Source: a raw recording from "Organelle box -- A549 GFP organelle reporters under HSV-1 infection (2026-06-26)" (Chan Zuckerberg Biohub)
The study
Live A549 human lung adenocarcinoma cells, each well carrying one GFP-tagged marker, are filmed uninfected or with mCherry-tagged herpes simplex virus 1 (HSV-1) at MOI 3. For this marker there are 32 infected fields (wells B5, C5) and 9 uninfected fields (well A5).

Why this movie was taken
It is one infected-well field of a systematic collection and was not chosen for what it shows. Four panels show one field: top left, GFP-tagged G3BP1, a stress granule marker (maximum projection, which may not span the cells' whole depth); top right, label-free phase reconstructed from brightfield (one plane); bottom left, the virus's mCherry, which fills infected cells (one plane); bottom right, Hoechst, DNA (one plane). Spinning-disk confocal, 0.352 µm per pixel. Seven frames, at 0, 3, 6, 9, 12, 15 and 18 h after virus was added. Cells can move, divide or detach unseen between frames. Contrast is fixed, fluorescence is reduced in size and shown with gamma 0.7, and the brightest parts can saturate. Bleaching, drift and focus are not corrected. Fields of one well may overlap.

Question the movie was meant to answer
Do the distribution and level of G3BP1, the viral mCherry signal, the nuclei and cell shape change over 18 h after virus is added, and if so when and in which cells?

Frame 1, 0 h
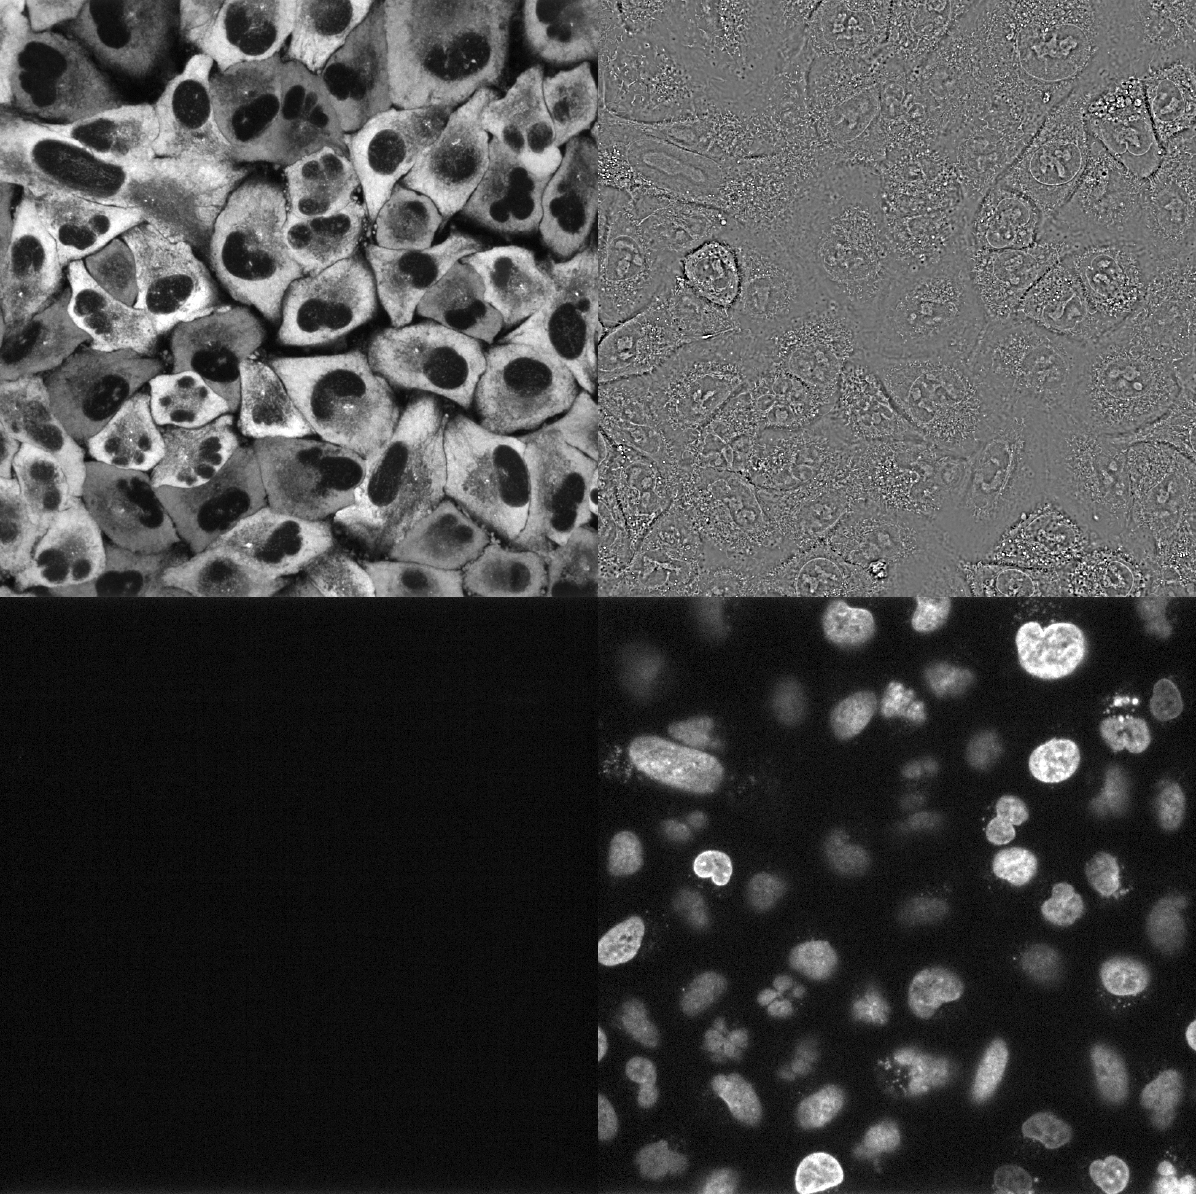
These A549 lung carcinoma cells form a nearly confluent epithelial sheet in which G3BP1 is in its resting state: GFP-G3BP1 fills the cytoplasm diffusely and is largely excluded from the nuclei. G3BP1 is an RNA-binding protein. In other work, when stress kinases such as PKR phosphorylate eIF2α and translation initiation stalls, mRNAs released from ribosomes help G3BP1 condense into stress granules. HSV-1 makes double-stranded RNA that can activate PKR, but it also encodes antagonists, including ICP34.5, Us11 and the RNase vhs, so the experiment asks whether granules form or are suppressed as infection proceeds.

At virus addition the cells show no widespread granules. Several contain a few tiny bright dots near the nucleus, too sparse to identify as stress granules. G3BP1 level differs between neighbours, probably reflecting uneven reporter expression. Viral mCherry is undetectable, as expected before viral genes have been expressed.

Phase shows nucleoli inside many nuclei, and most cells remain spread and attached. Many nuclei are kidney-shaped, lobed or split into several bodies, visible both in Hoechst and as gaps in G3BP1. Since this precedes viral expression, it is a baseline trait, possibly from earlier faulty divisions, and must not later be credited to HSV-1. Hoechst brightness also varies with nuclear height in its single plane.

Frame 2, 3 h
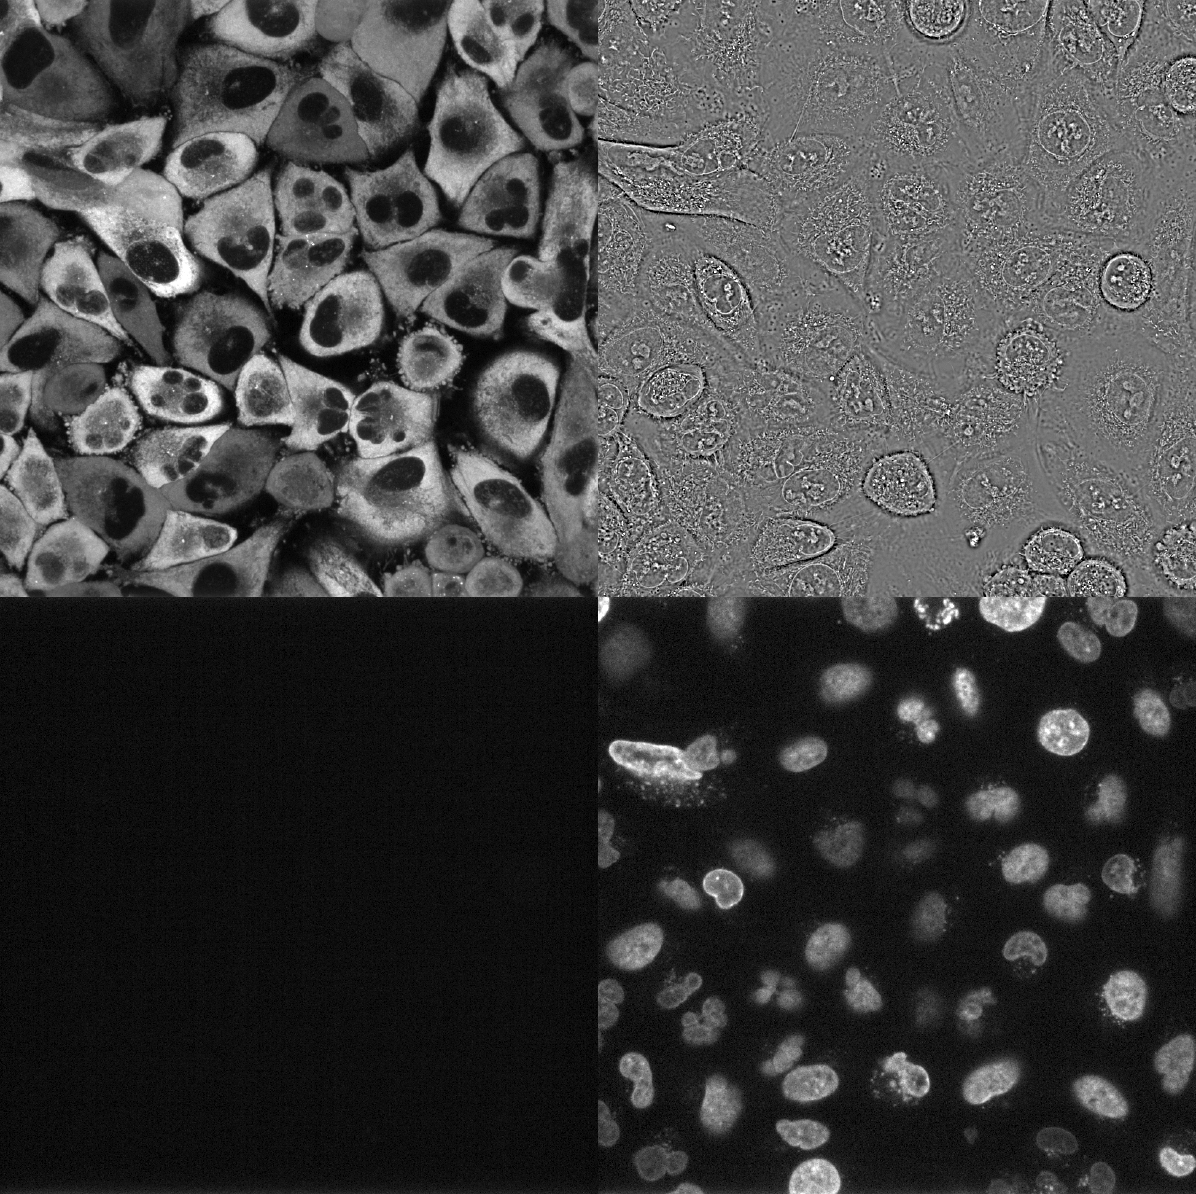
The sheet has loosened while G3BP1 has stayed in its resting state. Many cells have contracted or shifted, opening gaps between former neighbours. Several have rounded up, some with small surface protrusions or blebs and a thick outline in phase, including a cluster at the lower edge. Cells in uninfected fields, plated more sparsely, stay flat and spread over the same three hours, so the contraction probably follows virus addition. HSV-1 is known to remodel actin and round cells, but no reporter yet marks which cells are infected, and handling of the well, division or death may account for some rounding.

G3BP1 remains diffuse with only the same few perinuclear specks, which uninfected cells also carry, so there is no sign of widespread stress granule assembly. The nuclear gap looks shallower in rounded cells probably because cytoplasm overlaps the nucleus in the projection.

Viral mCherry is still undetectable. Viral entry and early transcription may have begun, since the reporter must be expressed and matured before it shows.

Where one cell had a horseshoe nucleus, two adjoining cells now have lobed nuclei facing each other, perhaps daughters of an unseen division. That would fit faulty mitosis as a source of the baseline lobing.

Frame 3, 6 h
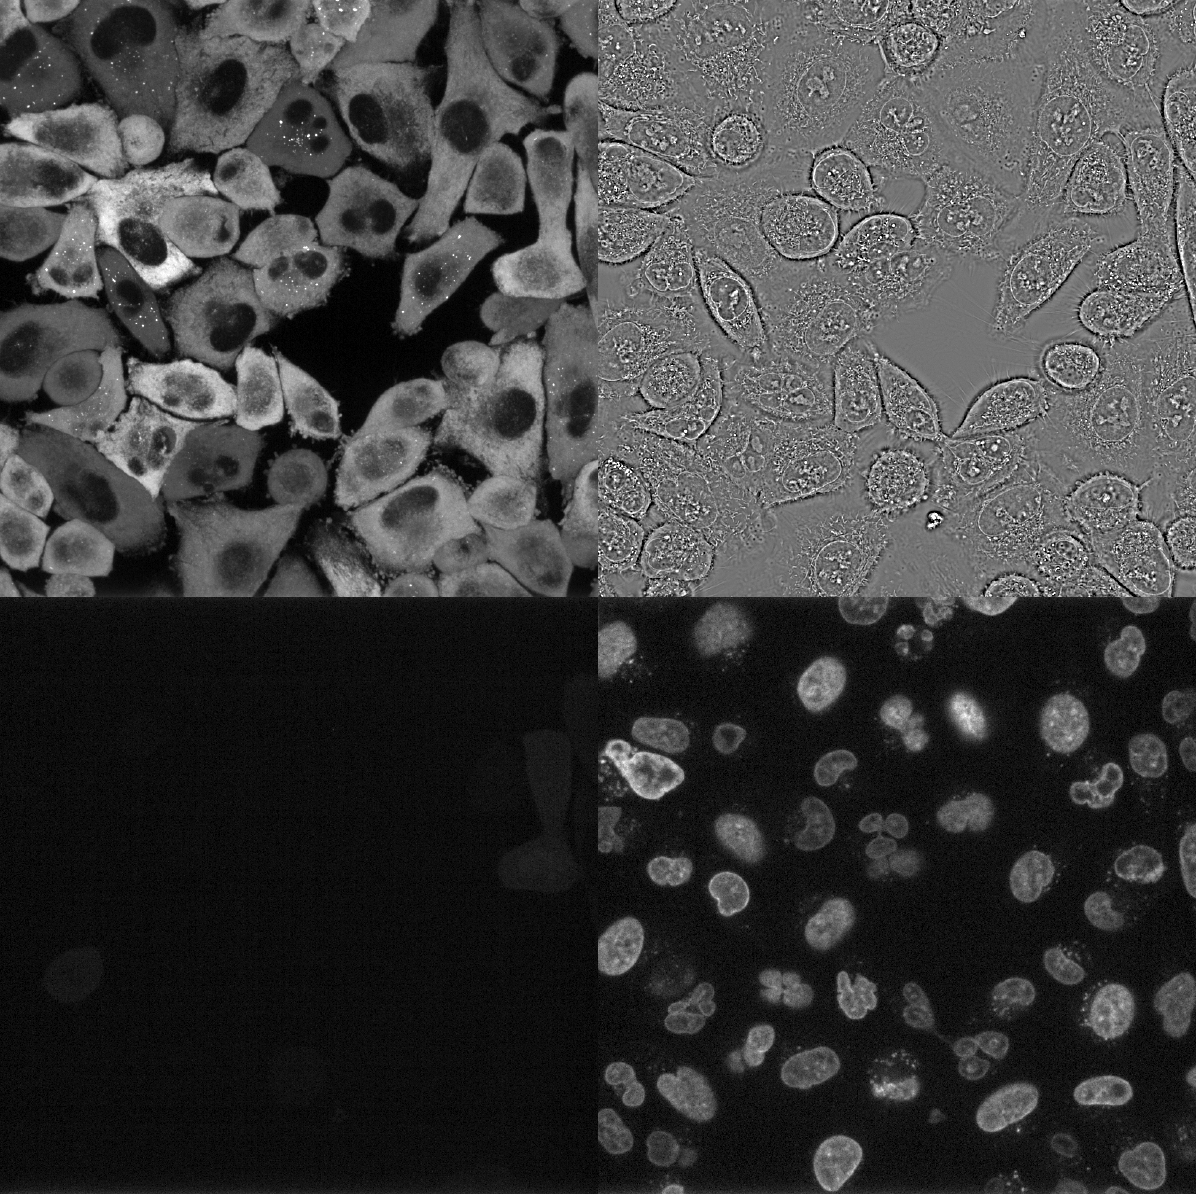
Stress granule-like condensates have now formed in a minority of cells, while G3BP1 stays diffuse in most. Bright G3BP1 dots stand out in the cytoplasm of a spindle-shaped cell, a multilobed-nucleus cell and several others that had few or none at 3 h. Translation arrest through PKR and eIF2α is a likely cause, but untested here.

Viral mCherry is just detectable in a few cells: a rounded one and an elongated profile, possibly two adjoining cells. Their G3BP1 has no obvious dots, and the dotted cells show no clear mCherry. Viral antagonists may be suppressing granules in the reporter-positive cells, while the dotted cells may be at an earlier or stalled stage of infection, or under other stress. Too few cells are positive to decide.

More cells have contracted, and a large cell-free gap has opened mid-field, mostly beside reporter-negative cells. A thin Hoechst thread joins nuclei of the probable daughter pair, supporting faulty chromosome segregation.

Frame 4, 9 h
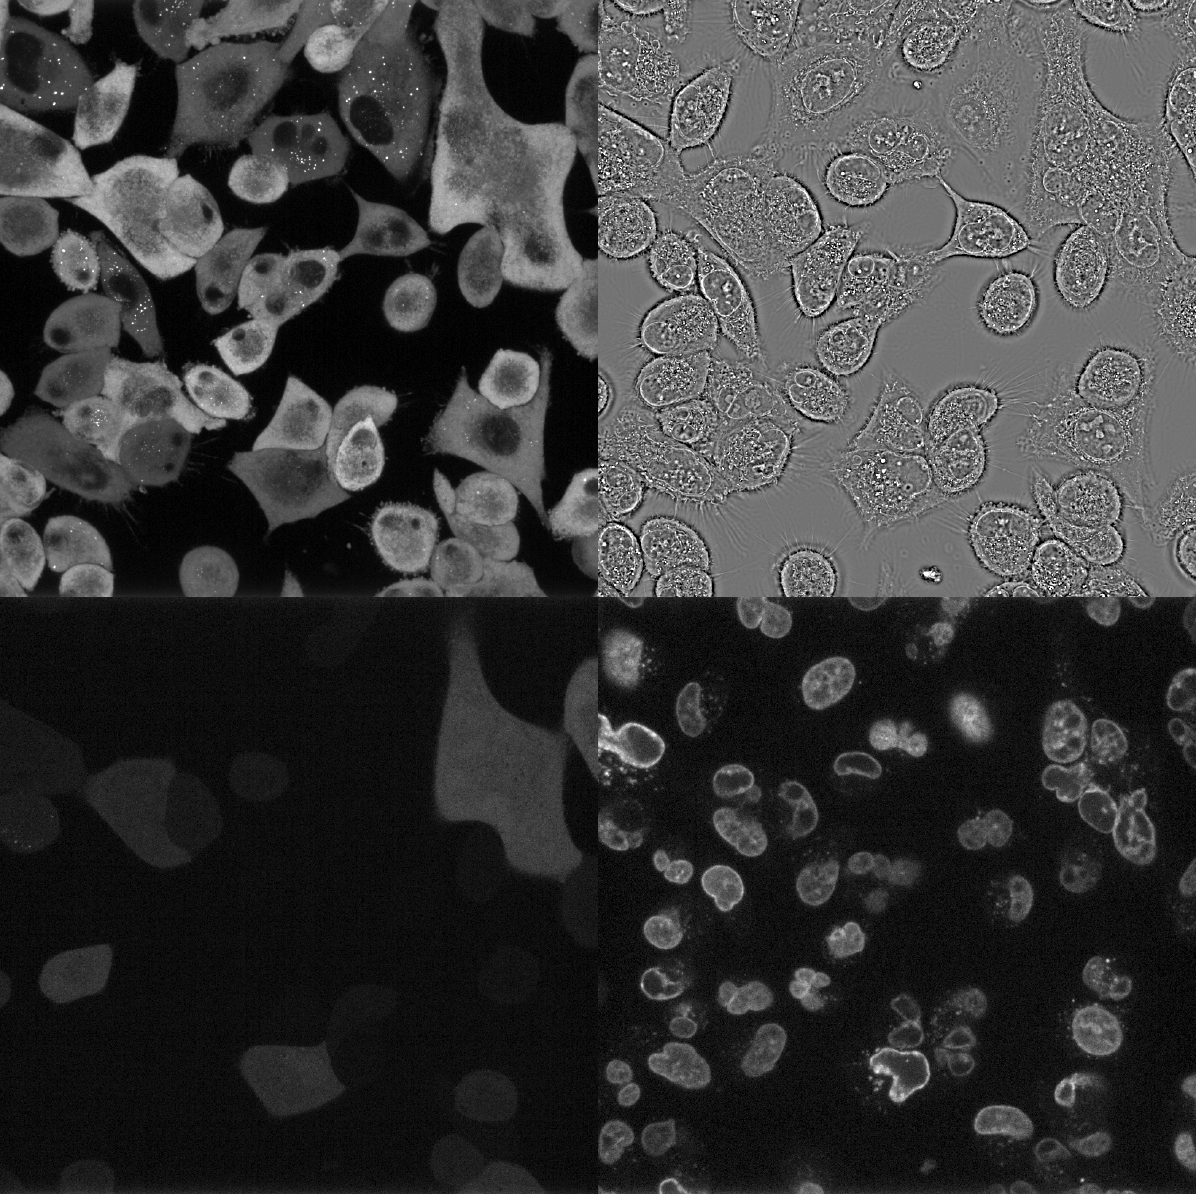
Viral gene expression has spread and strengthened, and infected cells appear to be fusing. Viral mCherry now fills many cells at different levels. The largest is a sheet-like cell where the elongated positive profile lay at 6 h, with continuous mCherry and G3BP1 around about five nuclei. At 6 h that area held separate cells with sharp G3BP1 borders, including a spread, reporter-negative cell with one round nucleus, so fusion with neighbours, probably through HSV-1 glycoproteins, fits much better than baseline lobing, although it fell between frames. A smaller fusion is likely left of centre: a strongly G3BP1-bright cell that had one nucleus and no reporter now has two nuclei and clear mCherry, and the faintly positive round cell beside it is gone.

The brighter mCherry-positive cells, including the syncytium, keep G3BP1 largely diffuse. Prominent condensates persist in reporter-negative cells, such as the spindle-shaped and multilobed-nucleus cells, and more dots appear in cells near the upper edge. This strengthens the inverse association, consistent with viral suppression of stress granules but not proof of it.

Many cells have retracted into rounded bodies trailing thin fibres, even weak or negative ones, whereas uninfected sheets keep filling in. Several nuclei show Hoechst concentrated at the rim, a pattern absent from uninfected fields, so it probably reflects viral replication compartments pushing chromatin outward (known for HSV-1, PMC5473834), although a few rim-bright nuclei predate it.

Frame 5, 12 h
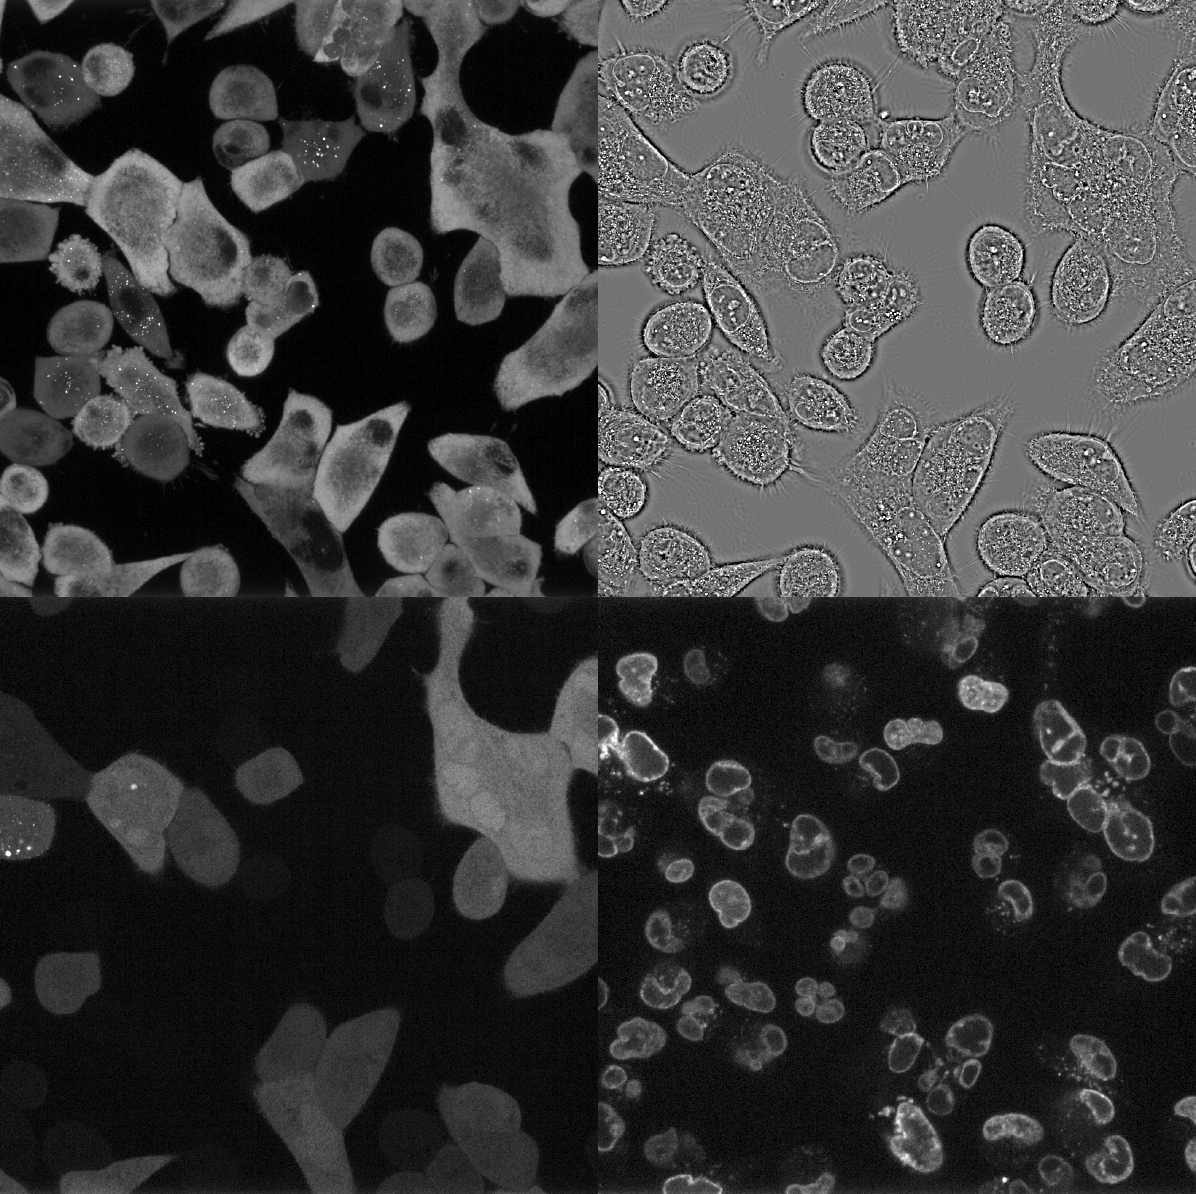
Viral expression is rising in cells already infected and switching on in more of them. mCherry has brightened strongly in the syncytium, where several nuclei now stand out above the cytoplasm, so the reporter reaches both compartments. Beside the positive cell at the lower centre, two neighbours that were negative or faint at 9 h are now clearly positive, through delayed onset or cell-to-cell spread. Adjoining positive cells mostly keep distinct mCherry levels and visible borders, and the syncytium still holds about five nuclei, so fusion has not obviously spread.

Stress granule-like condensates persist in the spindle-shaped and multilobed-nucleus cells and have become prominent in blebbing, reporter-negative cells at lower left. However, a moderately mCherry-positive cell beside them has also gained dots, so the inverse association is not strict: suppression may be incomplete or depend on infection stage. The brightest cells remain diffuse.

Some positive cells are now elongated and spread, so viral expression does not simply mean rounding. More nuclei look hollow with Hoechst at the rim, compatible with replication compartments displacing chromatin.

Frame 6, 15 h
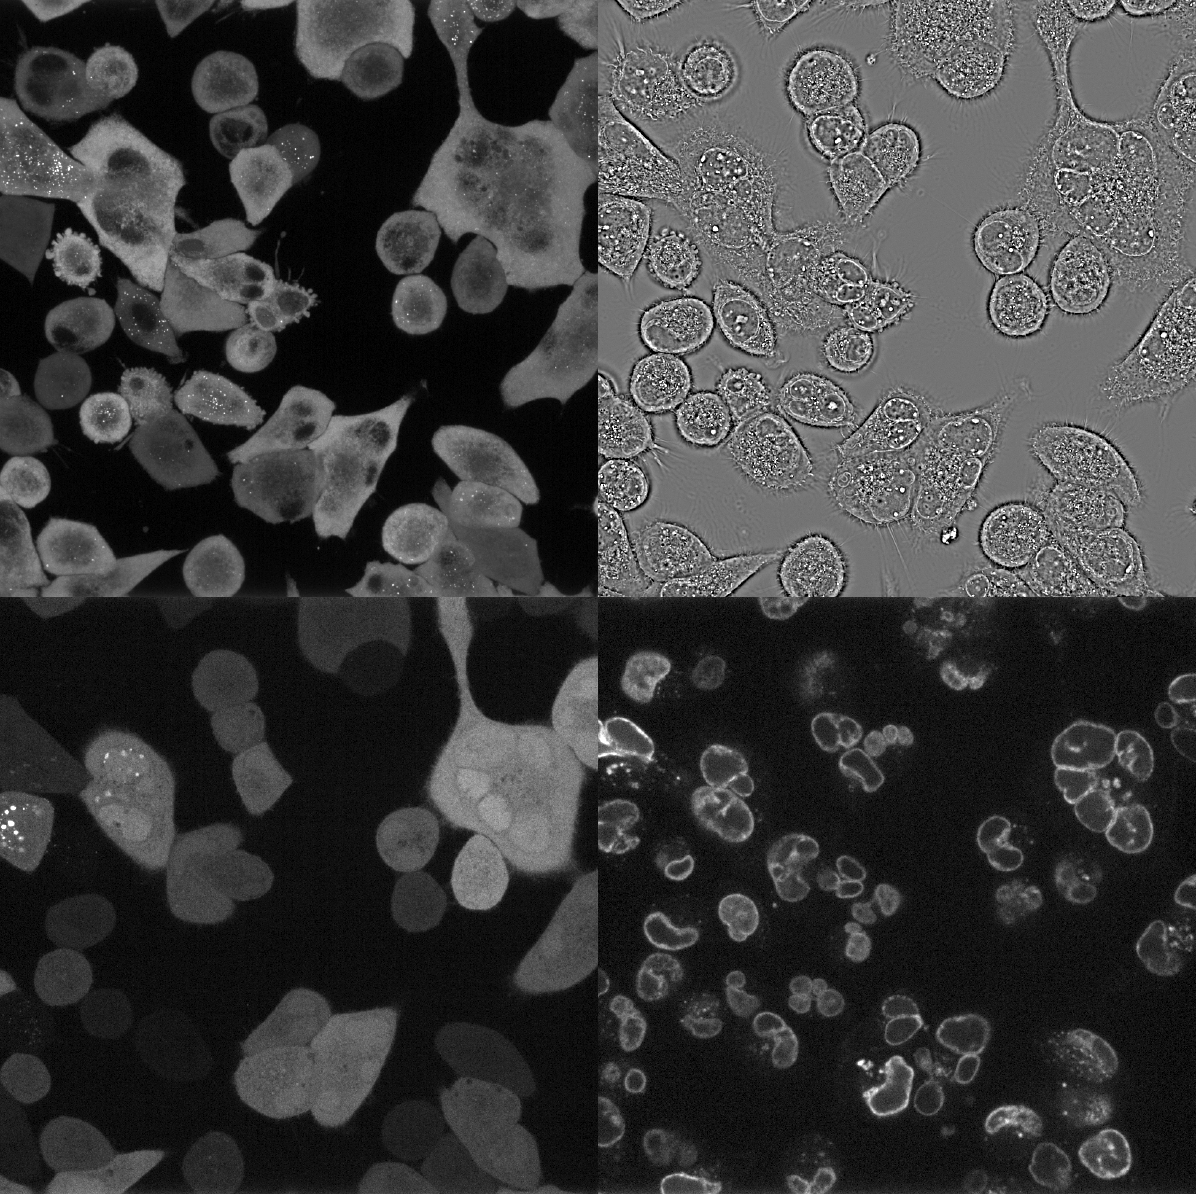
Late viral expression is now reaching cells that had lagged. The rounded cells near the upper centre, negative or barely detectable at 12 h, are clearly mCherry-positive, and earlier-infected cells have brightened. Delayed onset and cell-to-cell spread both fit. mCherry stands out in the nuclei of more cells. Two positive cells have more or brighter mCherry puncta without matching G3BP1 dots, possibly reporter aggregates or lysosomal material rather than stress granules.

G3BP1 condensates prove changeable. The moderately positive cell at lower left, dotted at 12 h, has rounded and lost nearly all its dots. Near the upper edge, what is probably the same cell that was dotted and reporter-negative at 9 and 12 h has rounded, turned weakly mCherry-positive and become diffuse. Both fit granules forming early and later being suppressed. Against a simple rule, a weakly positive cell near the left edge has gained many dots, and a cluster of puncta has appeared in the syncytium's upper arm, with a few in its body. The spindle-shaped, multilobed-nucleus and upper-left reporter-negative cells keep dots, though the upper-left cell has fewer; the multilobed one has rounded.

The syncytium has drawn its upper arm into a thin stalk. Its nuclei cluster tightly and some look swollen and hollow, compatible with expanding replication compartments, with no clear increase in number.

